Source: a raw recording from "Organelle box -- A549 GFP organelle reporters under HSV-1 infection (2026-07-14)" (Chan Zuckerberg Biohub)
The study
Live A549 human lung adenocarcinoma cells, each well carrying one GFP-tagged organelle marker, are left uninfected or infected with mCherry-tagged herpes simplex virus 1 (MOI 3) and imaged every 3 h on a spinning-disk confocal.

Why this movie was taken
It is one uninfected control field, from well B5, out of 18 control and 32 infected fields with this marker. The collection allows comparison of the organelle with and without virus; nobody chose this field for what it shows. Top left: GFP-PNPLA2, a marker for lipid droplets, as a maximum projection that may not span the cells' whole depth. Top right: label-free phase, one plane. Bottom left: the virus's mCherry channel, one plane; no virus was added here. Bottom right: Hoechst (DNA), one plane, so nuclei can be out of focus. Seven frames, at 0, 3, 6, 9, 12, 15 and 18 h after virus was added to the infected wells; 0.351 µm per pixel. Fluorescence is shown with gamma 0.7, and the brightest parts can saturate. Bleaching, drift and focus are uncorrected. Cells can move, divide or detach unseen between frames.

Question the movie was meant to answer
Without virus, how do the GFP-PNPLA2 signal, the cells and their nuclei look over 18 h, and does anything change?

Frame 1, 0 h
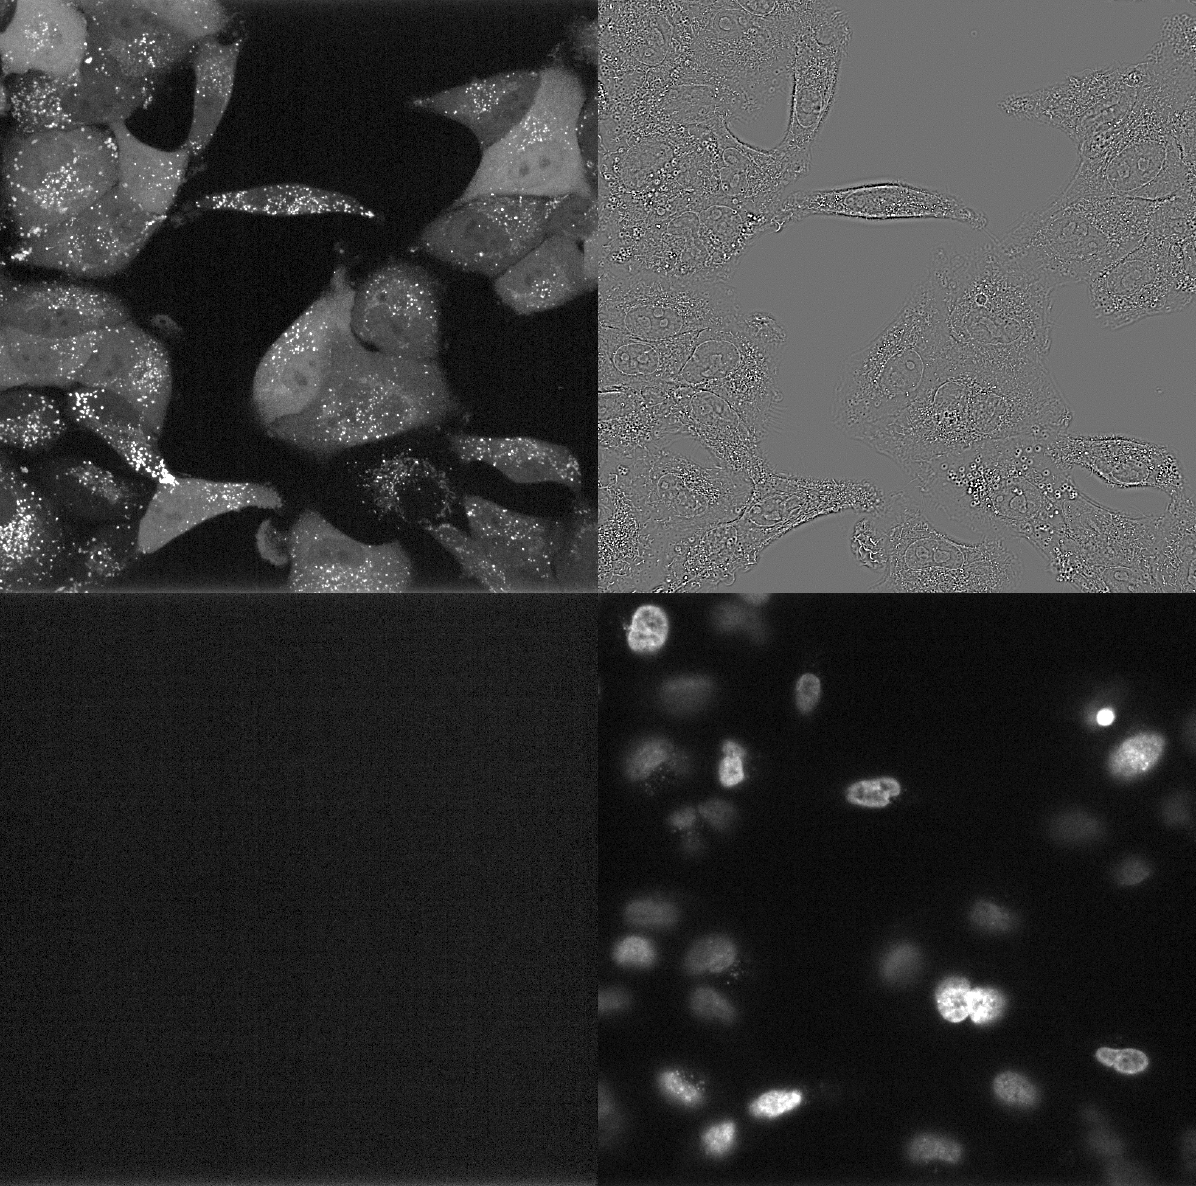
These A549 lung adenocarcinoma cells store spare fatty acids as triglyceride in lipid droplets. PNPLA2 (ATGL) is the lipase that begins breaking that store down: from other work, it moves between a cytosolic/ER pool and the droplet surface, where CGI-58 activates it and G0S2 restrains it. Its GFP tag therefore reports where the lipase sits, not how fast it works or how much fat is present. This uninfected field shows how much droplets, cells and nuclei vary without HSV-1.

At the start the cells are spread and attached in subconfluent islands, with room to migrate and divide. Nearly every cell has PNPLA2 puncta, probably droplets, over a diffuse pool that also covers the nuclei and spares the nucleoli. That pool could be soluble fusion protein or some freed GFP. Expression differs widely between neighbours: some have a strong diffuse pool, while a spindle-shaped cell and a narrow process beside it in the lower-left group are packed with puncta. One granular cell has little diffuse signal and a thread-like perinuclear pattern, perhaps another organelle or autofluorescence.

Most nuclei look interphase, some lobed or paired; one compact, intensely Hoechst-positive body is probably a dead cell's condensed nucleus. The mCherry channel holds only background, as expected without virus.

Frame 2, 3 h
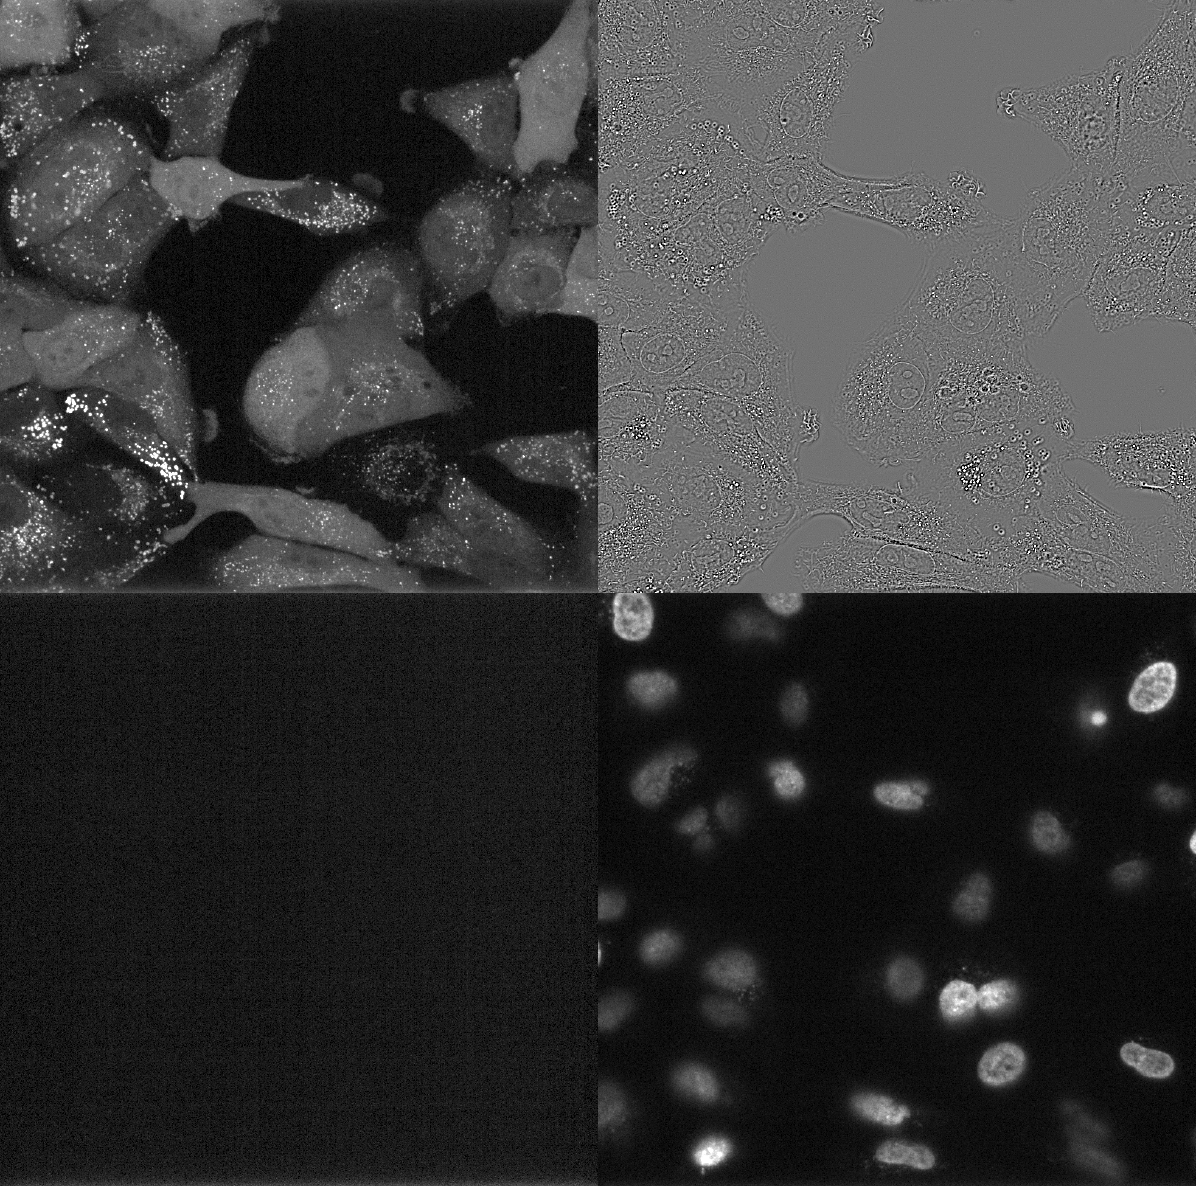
The cells are crawling and remodelling their shapes without virus, as expected of subconfluent A549 cells; open substrate falls from about a third of the field to a quarter. A cell with a strong diffuse PNPLA2 pool beside the puncta-packed process moves its body and nucleus roughly 37 µm across open substrate, leaving a thin tail. Another cell advances from the edge of the upper-left island, still touching it, and sends a process along the spindle cell, which shortens and broadens as its puncta gather toward one end.

PNPLA2's distribution shifts differently in neighbouring cells. Puncta in the lower-left process look coarser, perhaps because droplets grew or clustered, whereas those in the smooth, bright cell of the central trio look finer. One cell in the right-hand group now has a perinuclear rim of signal, compatible with the lipase's ER pool. Focus could contribute to all three changes, so they do not establish altered lipolysis. The paired-nucleus cell of the trio now holds several smooth-edged vacuoles that exclude diffuse PNPLA2, with faint Hoechst-positive specks nearby, probably swollen endosomes or lysosomes.

The granular cell keeps its odd pattern. No mitotic figure is visible, the condensed Hoechst body persists, and mCherry stays at background.

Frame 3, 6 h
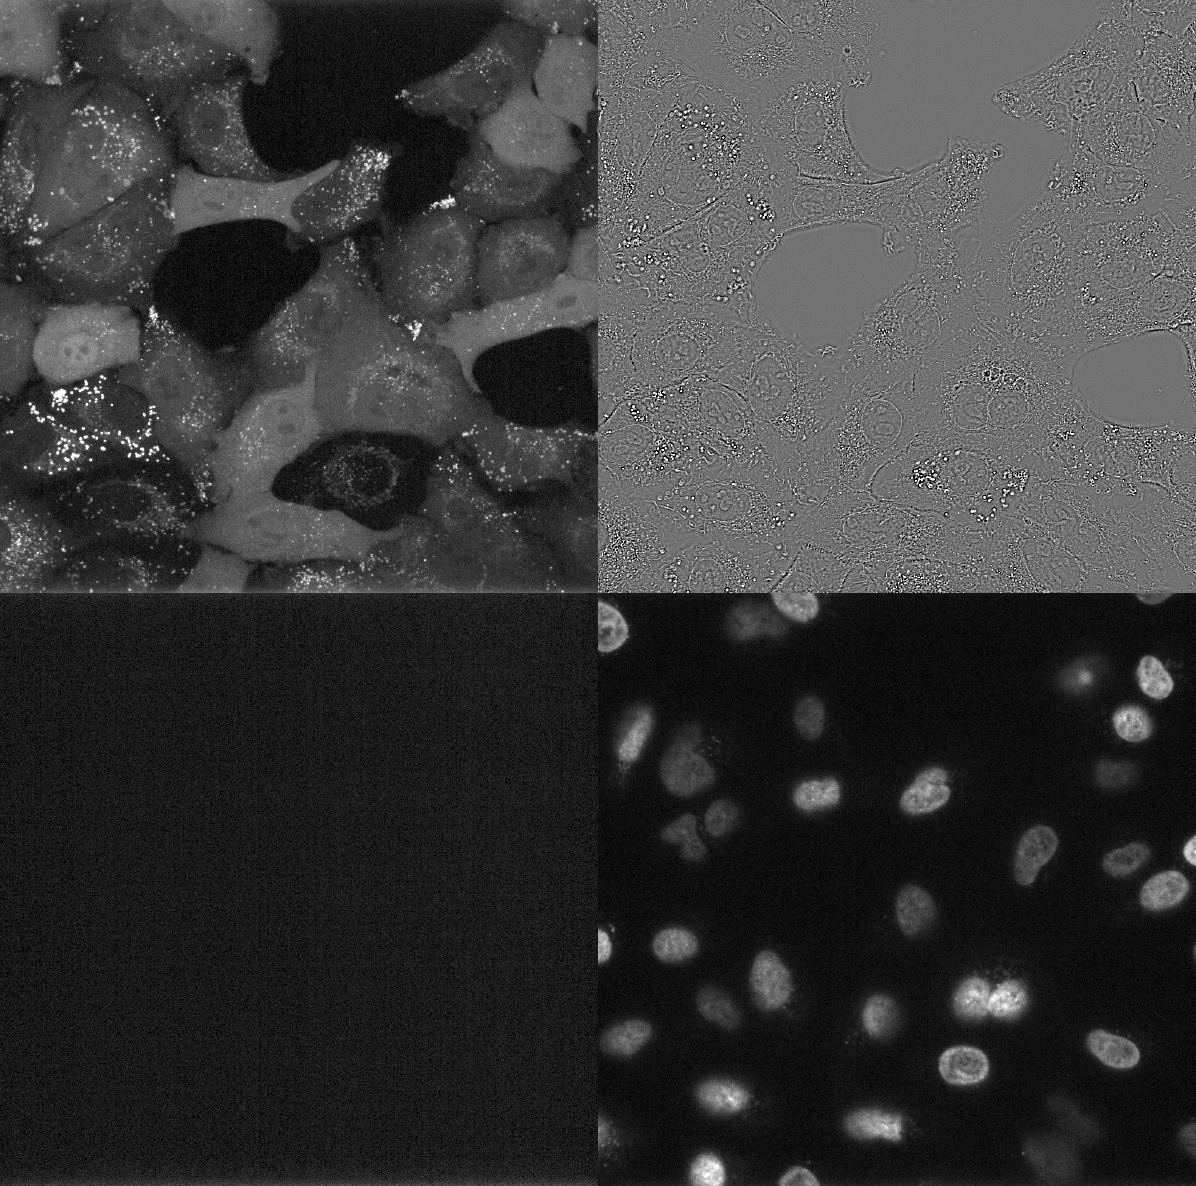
The cells keep spreading and migrating, so the islands merge and open substrate shrinks to a few gaps. The smooth, bright cell of the central trio stretches down to meet its neighbour, enclosing the granular cell, while another strongly expressing cell now extends across from the right-hand edge. In the upper-right group, two adjacent cells with similar diffuse PNPLA2 and nuclei roughly half the area of the single large one before them stand where that cell stood, so it probably divided between frames, though no mitosis was captured.

PNPLA2 rearranges as cells reshape. The puncta-packed process in the lower-left group has broadened around its nucleus and now abuts a second coarse-puncta cell already present at 3 h; its puncta stay coarse although spread out, weakening simple crowding as the reason they looked coarse. Their compact, strongly expressing neighbour has fewer visible puncta, and perinuclear signal stands out in several cells; redistribution or flattening and focus could explain both.

The condensed Hoechst body moves with a living cell's nucleus, so my dead-cell reading is less secure; engulfed debris is possible. mCherry remains at background.

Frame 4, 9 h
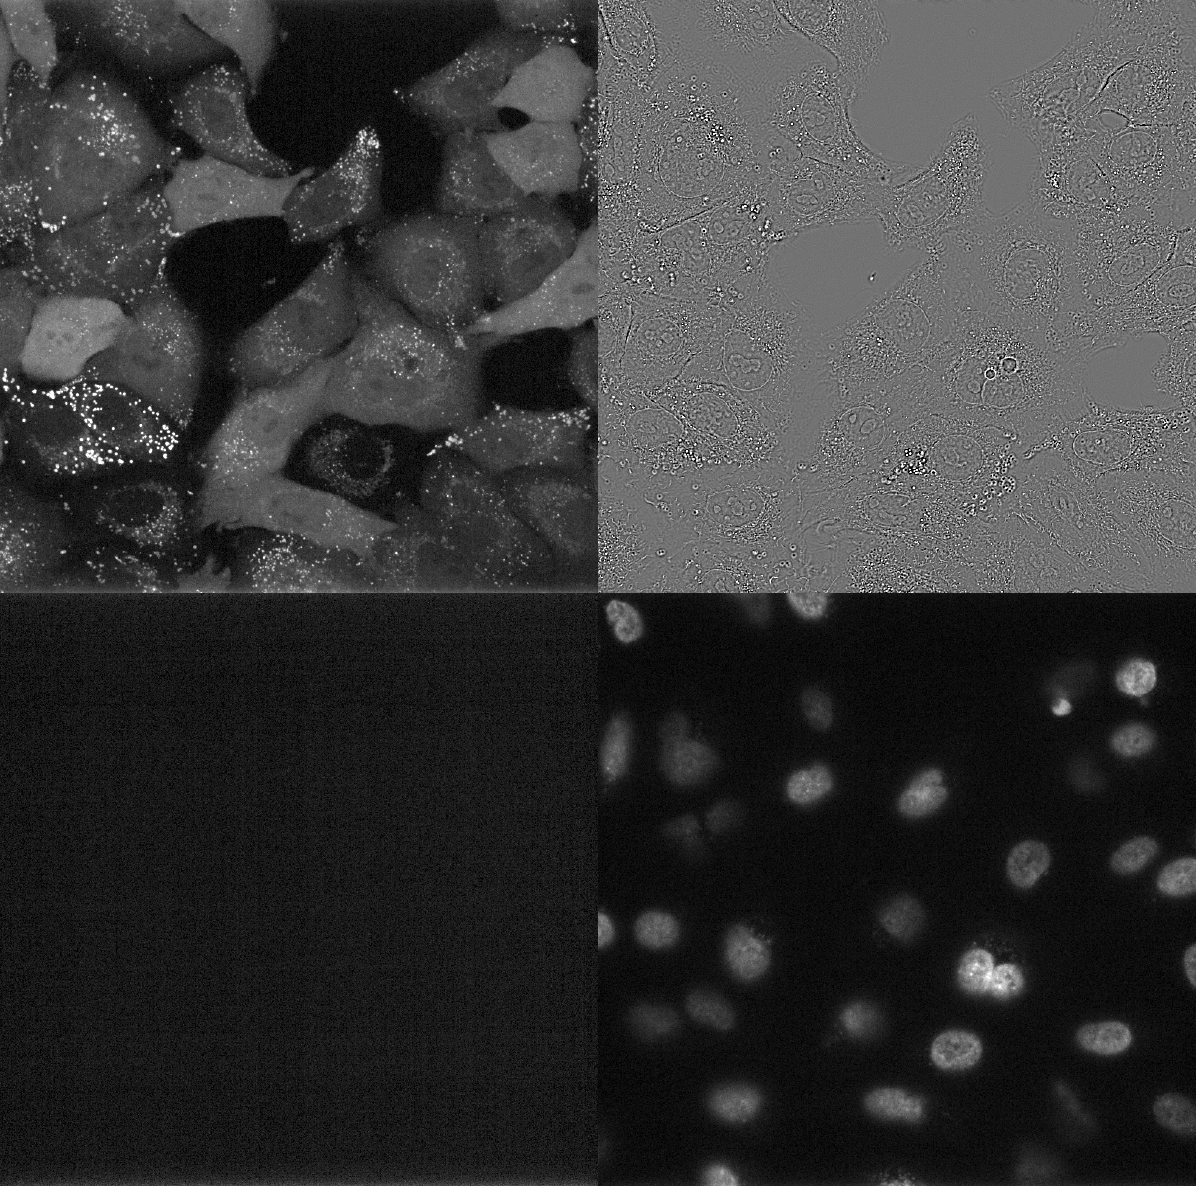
The cells are trading contacts as they migrate, so closure of the sheet is not one-way: open substrate stays near 16% of the field, as at 6 h. A gap reopens between the central trio and the cells to its left, and the strongly expressing cell at the right-hand edge pulls back to a thin tail. The pair I took for daughters stays side by side with separate nuclei, a thin dark boundary and a small hole between them, consistent with two cells.

The paired-nucleus cell in the centre keeps smooth-edged vacuoles beside its nuclei, as since 3 h, but they are now few and larger, the biggest about 6 µm across, perhaps by fusion or swelling. The larger one excludes diffuse PNPLA2 and carries no bright rim, so swollen endosomes or macropinosomes seem likelier than giant droplets. The two lower-left cells keep coarse puncta, now spread around both nuclei, with a boundary between them.

The condensed Hoechst body now lies beside its host's dim nucleus, not over it, favouring engulfed or adherent debris over part of that nucleus, although a micronucleus remains possible. mCherry stays at background.

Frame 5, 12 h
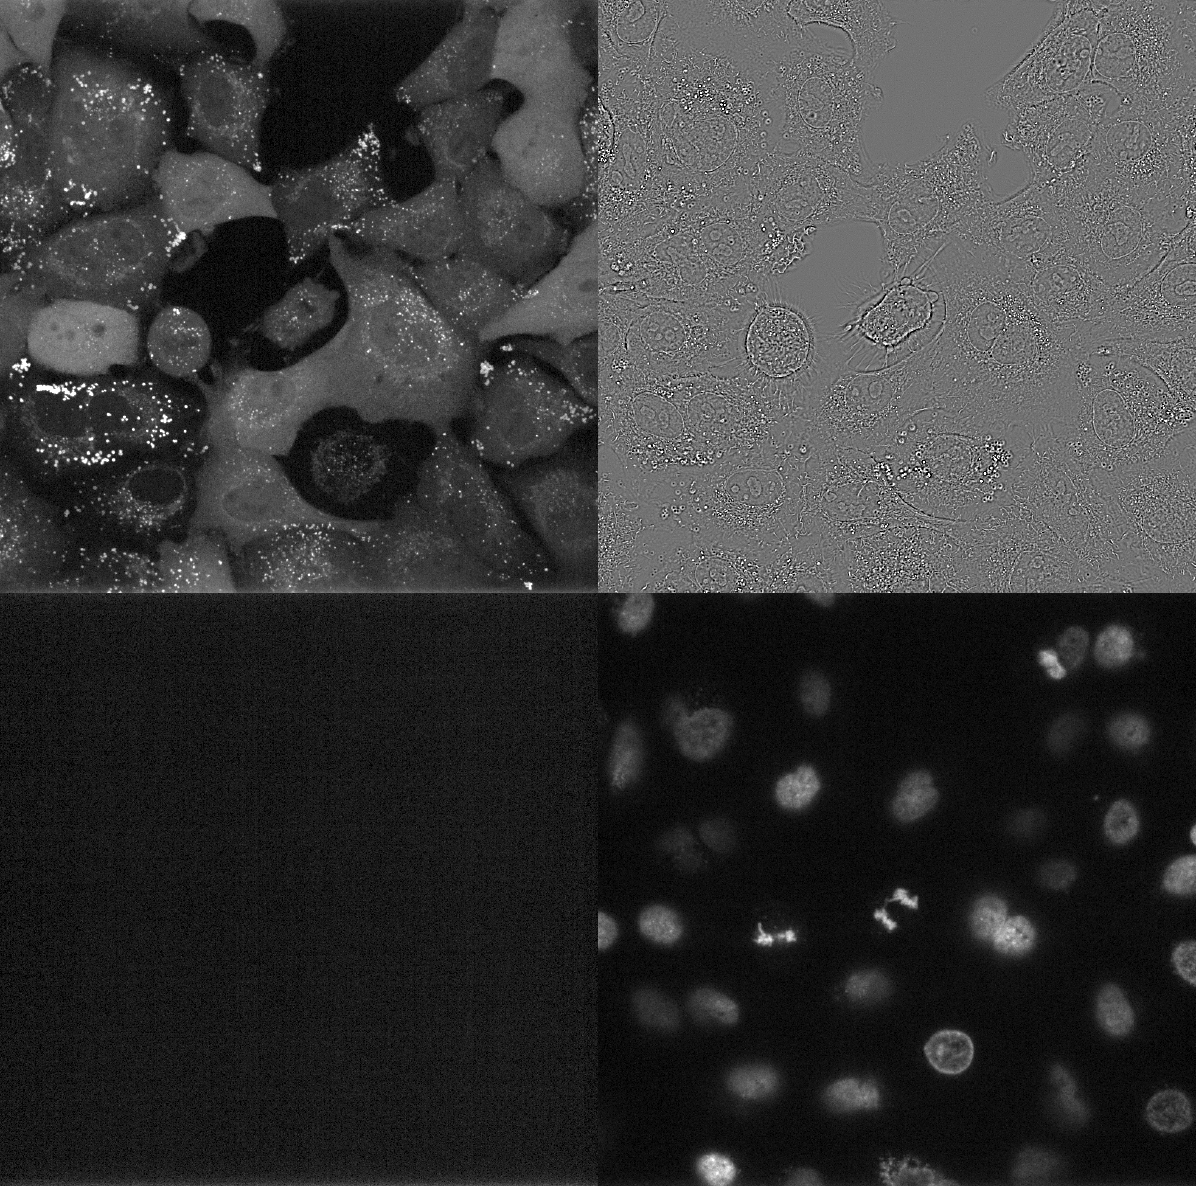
Cell division, only inferred at 6 h, is now visible. The cell below the central gap is in anaphase: its nucleus has become two condensed chromosome sets about 10 µm apart, still joined on one side by a thin Hoechst-positive strand, probably a bridge or lagging arm. Its neighbour has rounded up with condensed chromosomes in a ragged, plate-like row and an arm projecting; the row is thin in the middle, so metaphase is likely but early anaphase possible. Both keep retraction fibres, and PNPLA2 puncta remain in their cytoplasm. In the right-hand group, two nuclei of about half the area now stand near one large former nucleus, so another cell probably divided unseen.

The granular cell stays spread, but its PNPLA2 pattern has become a compact disc over a round nucleus with Hoechst-positive chromatin along its rim. Prophase and early apoptosis both fit; either way, marginal chromatin arises here without virus. Another rimmed nucleus lies at the right edge.

The presumed upper-right daughters no longer show a boundary: a broad neck of even diffuse PNPLA2 joins them, though their nuclei remain apart. Furrow regression or fusion would fit; overlap is possible.

The paired-nucleus cell's large vacuoles are no longer visible. The lower-left cells keep coarse puncta, some lined along their upper border. The condensed Hoechst body looks two-lobed beside its host's nucleus, and mCherry stays at background.

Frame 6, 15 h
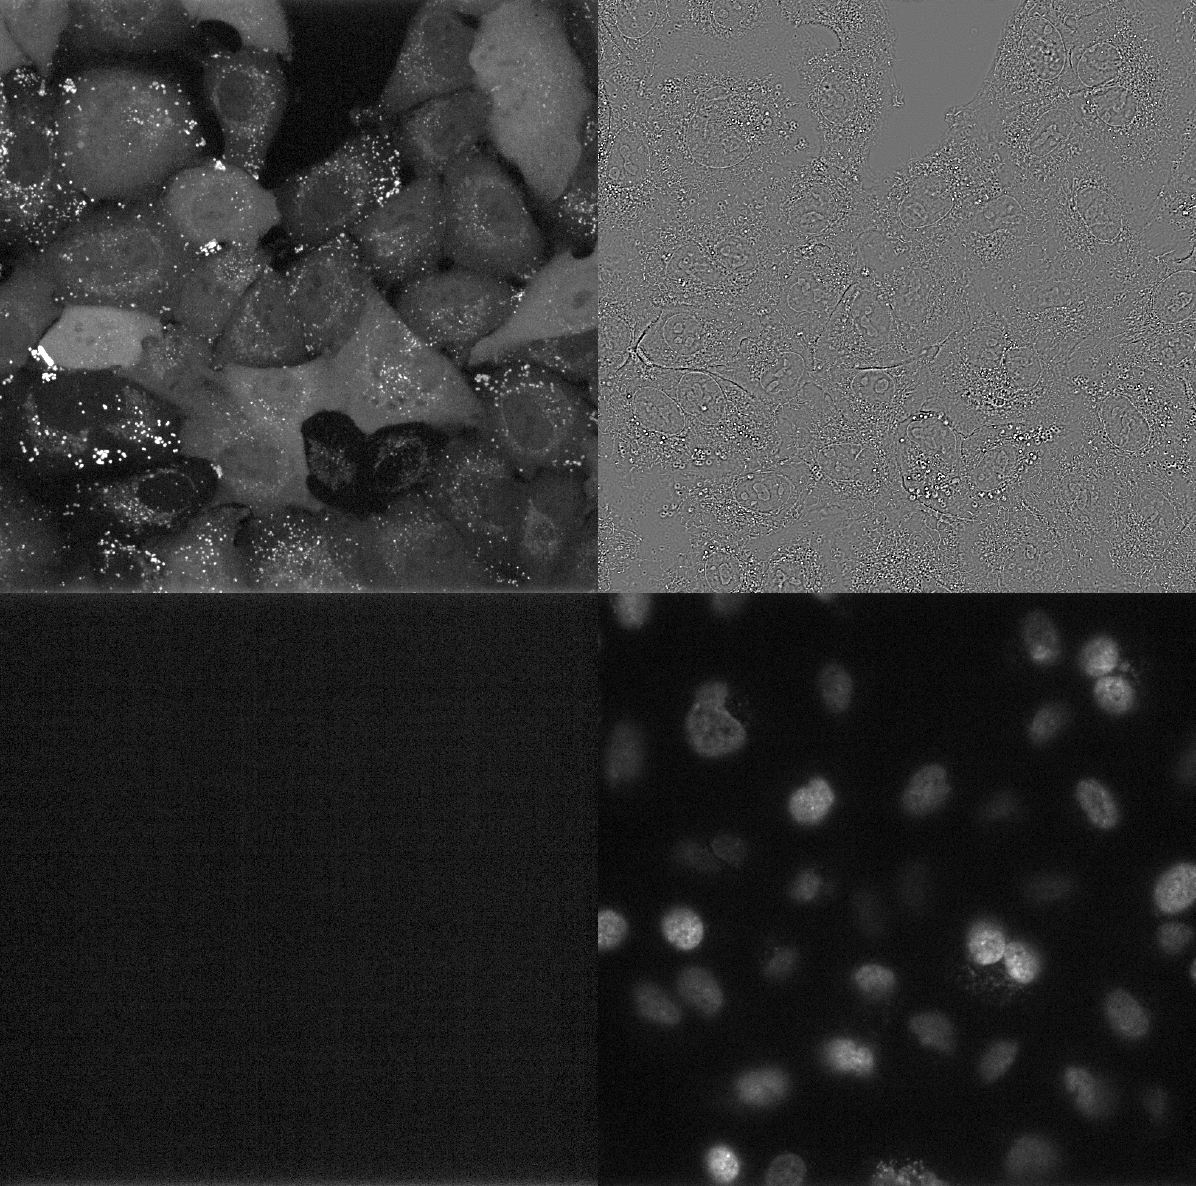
Dividing cells have respread and refilled the sheet, leaving about 6% of the field open. The anaphase cell has become two flattened, adjoining cells that spread across most of the central gap. Their nuclei are separate but dim, so the thin strand cannot be checked. Where the metaphase-like cell stood, two small nuclei about 28 µm apart now lie either side of the inner tip of the smooth, bright cell in the left-hand group, probably its daughters. Fine PNPLA2 puncta appear in all four cells, consistent with droplets being shared out at division.

The granular cell has also given way to two cells, each with an intact interphase nucleus and the same odd pattern with little diffuse signal. Its rimmed chromatin was therefore prophase rather than early apoptosis, and the pattern is inherited. The rimmed nucleus at the right edge is replaced by one much smaller nucleus, so that cell probably divided too, its second daughter not identified. The upper-right pair's nuclei now touch within one even PNPLA2 territory.

The lower-left cells lose the row of puncta along their upper border, while a compact bar appears above them at the left-hand bright cell's outer corner, perhaps the same droplets crowded together. The condensed Hoechst body is reduced to a brighter patch at its host's nuclear edge, so digestion or focus could explain its fading. mCherry stays at background.

